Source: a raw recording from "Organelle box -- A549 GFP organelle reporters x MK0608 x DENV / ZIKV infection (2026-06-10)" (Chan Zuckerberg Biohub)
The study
Live A549 human lung adenocarcinoma cells carrying a GFP organelle marker and an mCherry virus reporter are filmed with or without dengue or Zika infection, and with MK-0608 (an inhibitor of viral genome replication) or DMSO vehicle. The collection allows organelles and reporters to be compared across infection and drug arms.

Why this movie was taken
It is one of 9 fields of the uninfected arm with 30 uM MK-0608, a drug-only control; fields of one well may overlap. Top left: GFP-TOMM20 (mitochondrial outer membrane), maximum projection. Top right: label-free phase, one plane. Bottom left: mCherry pAL17, a Zika translocation sensor; from general knowledge, such sensors are anchored in the endoplasmic reticulum and move to the nucleus once cut by viral protease. Bottom right: merge, GFP green, mCherry magenta. Spinning-disk confocal, 0.352 µm per pixel. Only 4 frames, at 0, 6, 12 and 18 h after the first; drug addition time is not given. Cells can move, divide or detach unseen between frames. The projection may not span the cells' full depth. Contrast is fixed, gamma 0.7; bright parts can saturate. Bleaching, drift and focus are uncorrected.

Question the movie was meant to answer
Without virus but with MK-0608, do mitochondrial shape and distribution, reporter location and brightness, or cell number and appearance change over 18 h, and if so how?

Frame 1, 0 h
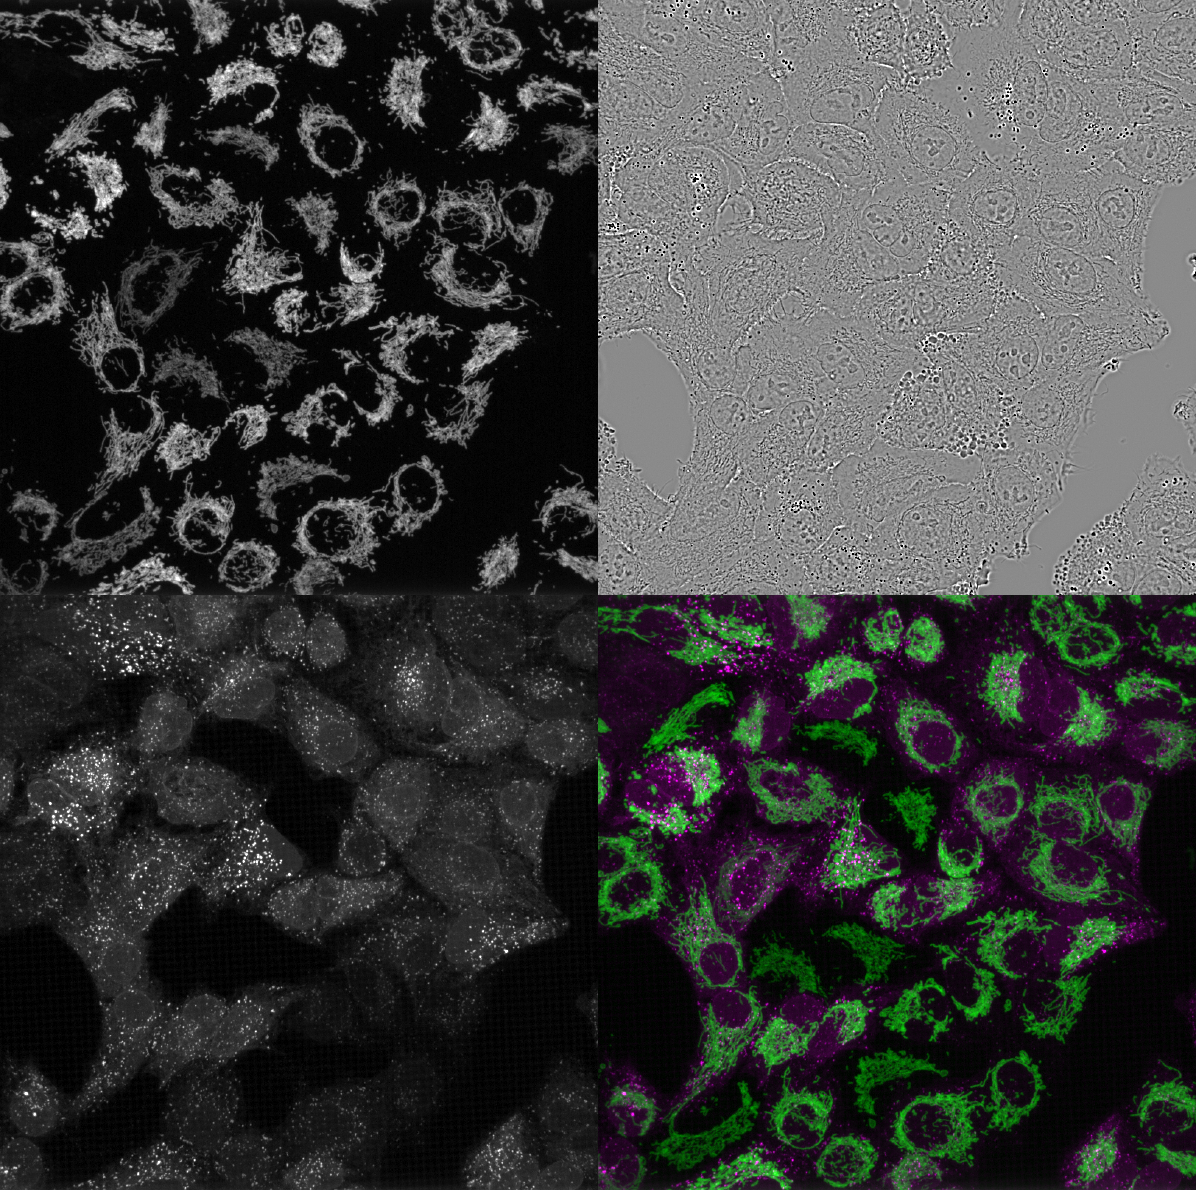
These A549 cells form a nearly continuous epithelial sheet with a few bare gaps, and the movie probes whether MK-0608 alone disturbs them. MK-0608 is a nucleoside analogue that stops viral RNA synthesis. Some related 2'-C-methyl nucleosides can also be used by the mitochondrial RNA polymerase, so mitochondria are a sensible place to look for toxicity.

GFP-TOMM20 outlines mitochondria, which normally balance fusion and fission while microtubules position them. Here most cells hold tubular networks that ring the nucleus or gather to one side of it, with finer threads reaching outward. A few cells carry shorter, clumped pieces. Brightness differs between neighbours, probably through unequal expression.

The cells look healthy in phase: flat and spread, with clear nucleoli and few rounded cells. Some are packed with refractile vesicles, possibly lipid droplets or lamellar bodies.

The pAL17 sensor is expressed unevenly, from nearly absent to bright, as a haze plus puncta, perhaps in lysosomes. Some nuclear regions already match or exceed the surrounding haze. With no viral protease present, that is background, perhaps free reporter, rather than evidence of infection. Since the time of drug addition is unknown, this is a starting reference, not necessarily an untreated state.

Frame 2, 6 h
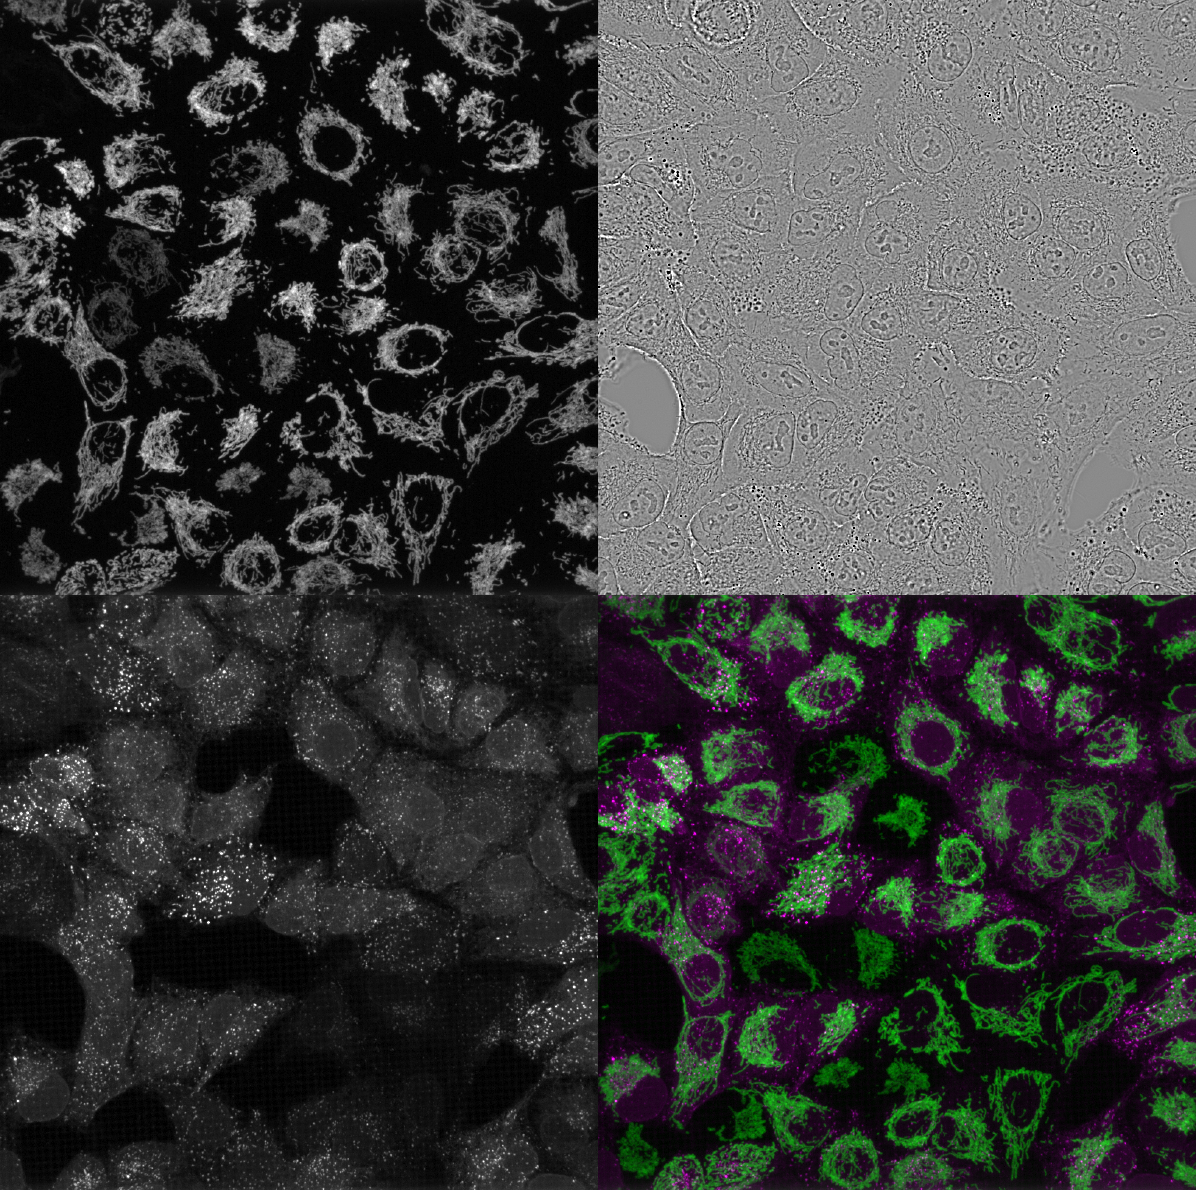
The sheet is closing its gaps, so cells exposed to MK-0608 still spread and migrate. The wide bare channel on one side has shrunk to two small openings, and the gap opposite is smaller too; bare surface falls from about 8% to 2% of the field. Cells moving in from outside the field probably help.

The cells also keep entering division. At one edge of the field a cell has rounded up with a bright rim in phase and no visible nuclear outline, and its mitochondria are short rods scattered through the cell body. That is most likely a mitotic cell: in other cells, CDK1-cyclin B phosphorylates DRP1 and fragments mitochondria so that both daughters inherit them [PMC7998912]. A dying cell is less likely, as it shows no blebs. Elsewhere, two weakly GFP-TOMM20-positive cells each appear to have been replaced by a pair of similarly dim neighbours, as expected of daughters, though mix-ups among moving cells remain possible.

Mitochondria otherwise remain mostly tubular, ringing nuclei or gathered to one side, with no sheet-wide fragmentation, collapse or loss of signal. Six hours may be too short to reveal slow depletion of mitochondrially encoded proteins.

pAL17 keeps its uneven haze and puncta without a consistent nuclear shift, as expected without viral protease. The largest cluster of refractile vesicles is no longer evident; relocation, consumption or a different focal plane could explain that.

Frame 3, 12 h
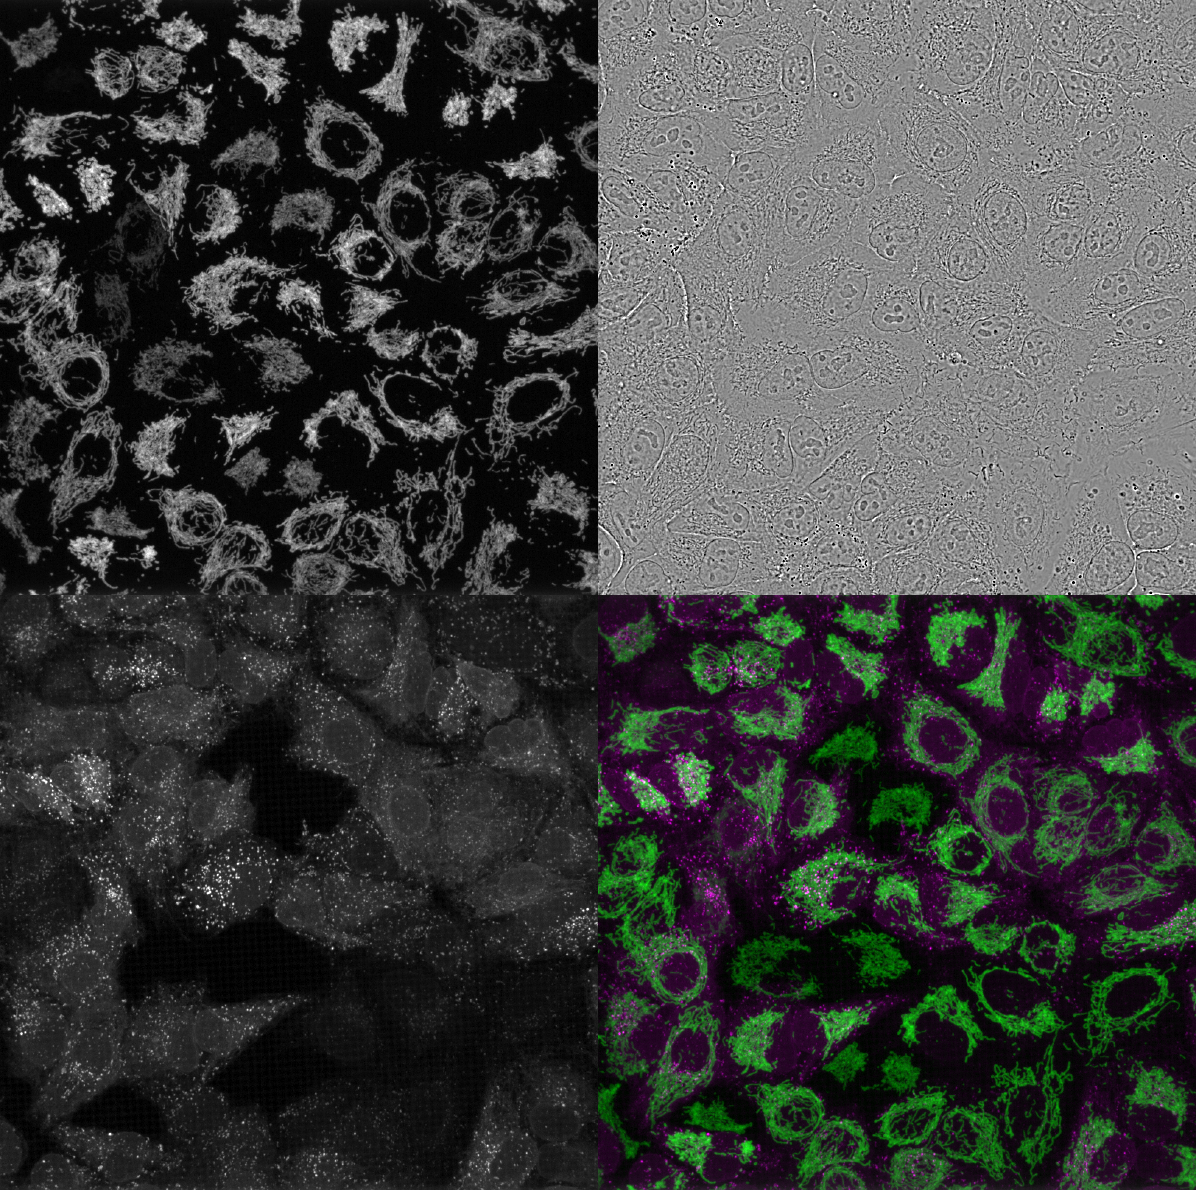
The sheet has now become essentially confluent: cells have spread or moved into all three openings left at 6 h, apart from perhaps a sliver at one edge. pAL17-positive cells occupy much of the former gap on one side. The remaining reporter-dark patches contain GFP-TOMM20-positive cells, so they mark low pAL17 expression, not bare surface.

Proliferation probably continues under MK-0608. The rounded cell seen at 6 h is gone, and close by lie two small, abutting cells with round tubular networks. They may be its daughters, with mitochondria re-fused after division, although cell movement makes that link uncertain. Near the centre, one cell with a broad mitochondrial ring appears to have been replaced by two smaller cells with smaller nuclei.

Mitochondria stay tubular but are rearranged cell by cell. One compact network has opened into a crescent around its nucleus, probably as the cell reshaped and microtubules repositioned it. Short, clumped mitochondria remain confined to a few cells, which argues against general drug-induced fragmentation.

pAL17 still shows no consistent nuclear shift. Its brightest puncta have dimmed, and only about half as many stand out as at 6 h. The brightest puncta also become fewer in uninfected DMSO fields over this interval, so this need not reflect the drug; turnover, bleaching or focus could explain it.

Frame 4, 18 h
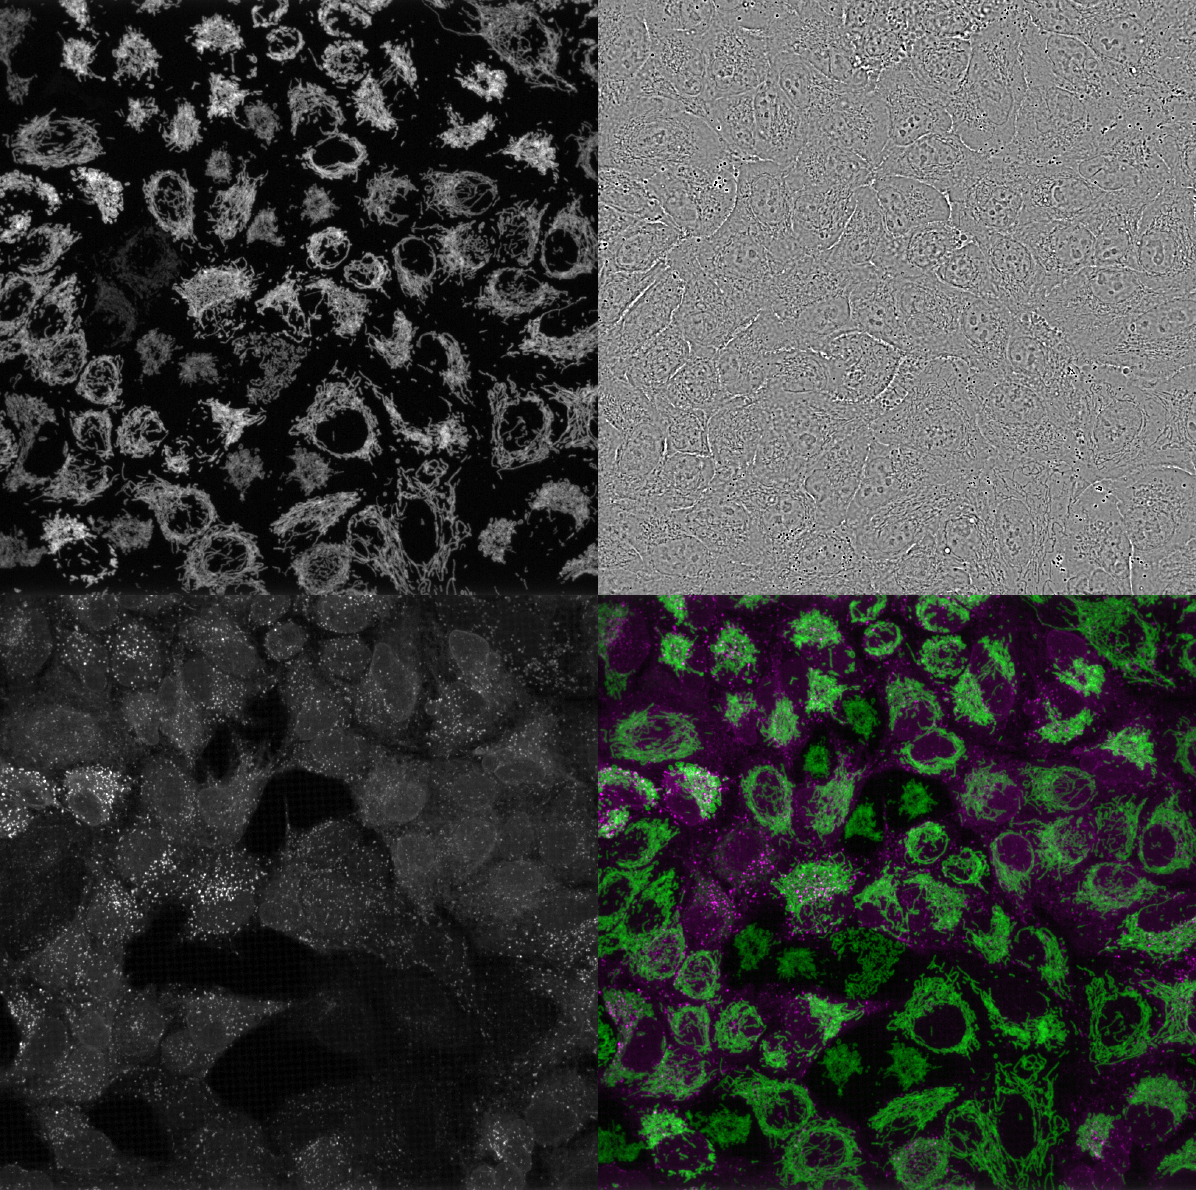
The sheet keeps gaining cells after closing its gaps, so proliferation under MK-0608 probably continues at confluence. In one pAL17-poor patch, two dim GFP-TOMM20-positive cells have apparently become four smaller ones, each with a compact mitochondrial cluster. In a second dark patch, one of two dim cells seems to have given way to two compact ones. Nearby, one ring-shaped network seems replaced by two small rings side by side. Matching brightness within each group supports division, though the divisions themselves fell between frames.

The other dim cell of the second patch now holds loosely scattered short mitochondria and has gained a bright, curved edge in phase. It may be starting to round up for division, as the 6 h cell did, although stress could look similar.

Crowding and recent division probably explain why many networks are more compact. Most remain tubular. A cell near the lower edge has a broken ring of fragments beside a bright clump, but such cells remain isolated.

pAL17 remains uneven, with puncta richest in a few cells, including two with clumped mitochondria. Some nuclei stand out from the haze, as at the start, without a sheet-wide shift. Phase shows no wave of rounding or detachment.

Over 18 h, then, density rises without obvious drug toxicity; subtle slowing of growth or respiration would need a quantified comparison with the DMSO arm or functional assays.

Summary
A549 cells form an epithelial sheet that spreads, migrates and divides to cover bare surface, while microtubules and fusion-fission balance shape each cell's mitochondria. At 0 h wide gaps left about 8% of the field bare. By 6 h this was about 2%, and by 12 h cells had nearly filled the field. Cell density continued rising to 18 h. A rounded, probably mitotic cell at 6 h, and single cells apparently replaced by similarly labelled pairs at 6, 12 and 18 h, indicate continuing division. No separation into daughters was captured, and immigration probably contributed.

GFP-TOMM20 showed mostly tubular mitochondria throughout, ringing nuclei or gathered beside them. Individual networks opened, rotated or compacted as cells moved, divided and crowded; many were smaller by 18 h. Short, clumped or broken mitochondria stayed confined to a few cells, including the probable mitotic one.

pAL17 remained a patchy haze with puncta. Some nuclei stood out from 0 h onward, but no consistent nuclear shift developed, as expected without viral protease. The brightest puncta fell to about half their number by 12 h. No wave of rounding or detachment appeared.

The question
With MK-0608 and no virus, cell number rose and the gaps closed (0, 6 and 12 h), with further crowding at 18 h. Mitochondria remained mainly tubular in all four frames; their rearrangement and compaction fit movement, division and density. pAL17 kept its uneven distribution without progressive nuclear entry, unlike a Zika-infected DMSO field of the same experiment, where bright nuclei accumulate. The brightest puncta dimmed, possibly through turnover, bleaching or focus. Cells stayed attached and spread.

The movie answers partly. Two uninfected DMSO fields also close their gaps, keep mainly tubular mitochondria and lose bright puncta, so none of these changes need be due to the drug. That argues against gross toxicity but cannot exclude slower growth, because the fields started with different bare areas and each arm comes from one well. Unknown drug timing and six-hour gaps also limit it; TOMM20 does not report respiration.

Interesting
First, pAL17-poor patches persist while cells inside them apparently divide, and their probable daughters also lack reporter. This could mean clonal silencing or loss of the transgene. I am moderately confident in the pattern, less in its cause. Frequent imaging with lineage tracking, then sorting and measuring reporter DNA and RNA, would test it.

Second, a few cells near one edge combine dense pAL17 puncta with clumped mitochondria from 0 to 18 h. Reporter overload, lysosomal stress or a less healthy subpopulation could explain this; individual identity and causation are uncertain. LAMP1 and ER staining, reporter titration and a closer DMSO comparison would help.

Third, short scattered mitochondria appear in a rounded cell at 6 h and, less completely, in a dim cell with a bright curved edge at 18 h that earlier held a denser network. Mitotic fragmentation through DRP1, driven by CDK1-cyclin B [PMC7998912], would fit both. Two small abutting cells with tubular networks lie near the first one's position at 12 h, as if daughters had re-fused their mitochondria. I am fairly confident for the 6 h cell and unsure for the 18 h one, where stress could look similar. Minute-scale imaging with a chromatin marker and membrane-potential dye would separate these possibilities.

